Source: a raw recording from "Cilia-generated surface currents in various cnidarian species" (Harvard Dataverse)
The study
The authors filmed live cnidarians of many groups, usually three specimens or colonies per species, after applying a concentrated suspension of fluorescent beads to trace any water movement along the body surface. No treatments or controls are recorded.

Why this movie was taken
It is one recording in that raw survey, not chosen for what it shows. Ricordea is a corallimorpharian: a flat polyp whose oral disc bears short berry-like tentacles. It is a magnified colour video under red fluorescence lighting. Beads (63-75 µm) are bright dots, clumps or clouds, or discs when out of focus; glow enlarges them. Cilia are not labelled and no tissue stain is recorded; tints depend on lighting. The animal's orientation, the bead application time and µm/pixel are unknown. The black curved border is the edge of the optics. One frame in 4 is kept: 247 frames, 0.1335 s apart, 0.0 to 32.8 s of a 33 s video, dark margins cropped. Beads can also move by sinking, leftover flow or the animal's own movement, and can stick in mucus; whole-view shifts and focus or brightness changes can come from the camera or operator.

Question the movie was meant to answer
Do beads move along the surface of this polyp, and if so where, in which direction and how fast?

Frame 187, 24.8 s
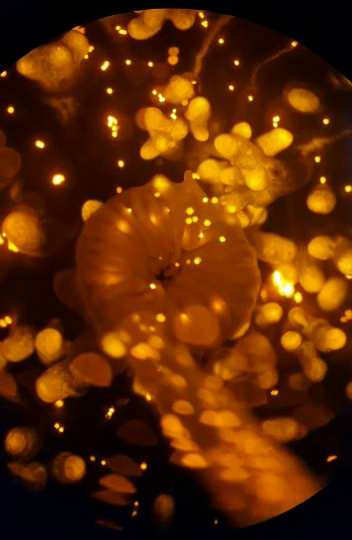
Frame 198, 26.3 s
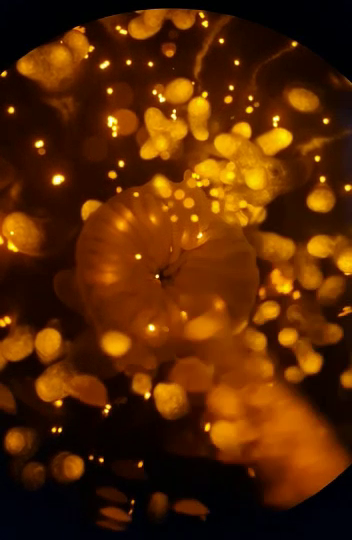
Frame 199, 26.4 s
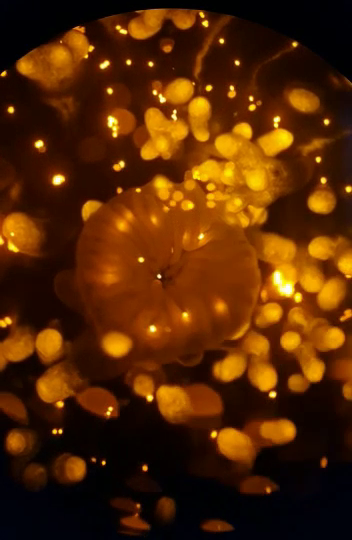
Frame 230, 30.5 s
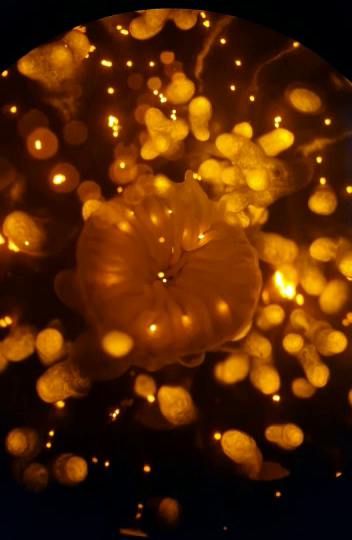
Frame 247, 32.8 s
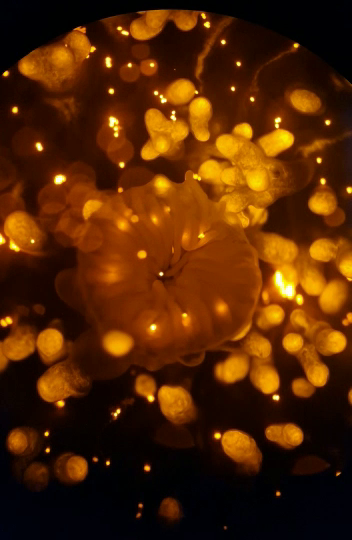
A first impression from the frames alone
Beads run inward sharp and leave outward blurred, suggesting two stacked layers of opposite flow. Seen: after the last pulse two beads move toward the mouth while in focus, at about 0.05 and 0.24 cone widths per second, arriving at or just short of the lip near 29.2 s. Both then move outward at about 0.07-0.1 while becoming blurred, as if lifting. Beads above them glide sideways. Inference: inflow along the epidermis turns upward at the mouth and returns overhead. That could resample particles repeatedly and renew water at the mouth. The fivefold difference in inward speed may report different heights in a steep near-surface flow. Only two tracks support this.

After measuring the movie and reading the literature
Beads run to the mouth, then back out
On one flat coral-like polyp, a few tracer beads slid in sharp focus to the mouth and then travelled back outward blurred, which suggests, but does not prove, water flowing in along the skin and out above it.

Ricordea is a flat polyp with a raised oral cone. The first reader saw two beads run to the mouth in focus and leave it blurred, and proposed inflow along the skin beneath outflow.

What is missing comes first. No file resolves height, calibrates blur, blocks cilia or shows a second usable animal, and I did not subtract overhead drift. One repeat on the same polyp, caa1ac, came out null: outward beads were wider in 8 of 13 beads and 17 of 29 shared cells.

The observation itself holds, for 2 of 2 beads. Bead A creeps in at about 0.05 cone widths per second, narrowing from 5.5 to about 4 px; a bead then leaves the lip along the same projected path and widens from 5.6 to 8.1 px. Bead B enters four to five times faster, turns about 17 px from the mouth centre, and widens from 3.6 to 6.3 px. Both identities are probable rather than certain: A meets another bead at frame 223, and B dims at its turn. A fixed spot changes size, so focus was not perfectly constant, but the neighbouring lip bead stays small while A swells.

Projection matters. These are top views, in which side-by-side sectors, a sloping cone or drifting beads can look like layers. Fixed spots and track fragments can also inflate counts.

The best support is fa6581, which shows the same polyp for 50 seconds without a visible pulse in sampled frames. Inflow does not slow. After 10 s, a cut chosen after inspection, outward beads are wider in 21 of 22 patches that hold both directions and in 10 of 12 beads. Over the whole movie this falls to 30 of 43 and 13 of 21. Four of four listed beads with both phases that turned within 14 px of the mouth widened, and some inward beads pass behind folds. Against this, short windows around turns agree only partly, and the outflow sector is not the same part of the body in different takes, so no roll fixed to the body is shown.

I favour inflow near the skin with outflow above, at about 60%, for part of the cone of this one polyp. Ciliary drive, closed circuits, particle resampling and speed as a readout of height are untested. Drift of lifted beads is the strongest rival.

The source reports inward and outward domains and calls Ricordea mainly outward, from planar tracks. The nearest paper opened, on black corals, describes almost this circulation, and Porites has cilia-dependent vortices. What is left as new is a probable further case in a corallimorpharian, and a warning that direction labels may depend on height. A focus sweep with ciliary arrest in several polyps would decide it.

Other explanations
1. Beads lifted at the mouth, then carried by overhead drift, no closed cell: about 20%. For: main outflow is along the drift; outflow sector differs between takes. Against: in fa6581 outflow fans from the mouth, and tracks 148, 162, 239 turn back inward, though outer turns there do not consistently sharpen. Drift was not subtracted.
2. In and out sectors side by side (the source's 'stellar' pattern), with height differences coming only from the slope of the cone and focus: about 15%. For: caa1ac null. Against: 21/22 shared 15 px cells in fa6581 after 10 s.
3. Leftover pipette flow: about 10%. For: main movie shortly follows a pulse; fa6581 contrast changes after 10 s. Against: inflow does not decay over 50 s and no pulse is seen in the sampled frames (1 in 20).
4. Reversal in time: about 7%. For: both main beads turn within 1.5 s. Against: both directions share cells and 5 s windows in fa6581.
5. Focus or tracker artefact: about 5%. For: fold spot varies. Against: A swells while the neighbouring lip bead stays small.

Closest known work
Nearest: PMC13319206 (passages opened), black corals. Ciliary flow moves up toward the mouth opening then laterally toward the tentacles, with vortices and outward-directed flow at the mouth. Same circulation; differs in animal group and in having side-view PIV.
PMC7200650 (passages opened), Porites: near-tissue vortices of 200-500 um, absent when cilia are arrested. No mouth-centred roll in the passages read.
PMC13111671 (source, passages opened): in and out domains in Ricordea, planar.
PMC4169935 (Shapiro 2014): not available, known only as cited. Lewis and Price: known only as cited.
Left as new: a probable case of this circulation on one corallimorpharian polyp, and the hint that its 'outward' label may depend on height.

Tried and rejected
First automatic trackers: noisy at static highlights. All-track pairing: main 6/8 (p=0.028, but medians 6.43 in and 6.37 out), caa1ac 11/24 (p=0.56), fa6581 22/33 (p=0.025); cells 7/10, 25/48, 43/57; contaminated by fixed spots and drift discs, so not relied on. Turn test: contaminated by a fixed spot in fa6581 and blind to the visible turns in the main movie, so its zero there does not count; its clean counts are given above. The a check filters (spot excluded, diameter 9 px or less, radial speed over 4 px/s, 10 s cut) were set after earlier looks and its p values are exploratory; tracks may also be fragments of the same bead, so n is not the number of beads. Specimen 1: camera drift about 55 px, mouth not identified. Not run: overhead-drift subtraction.

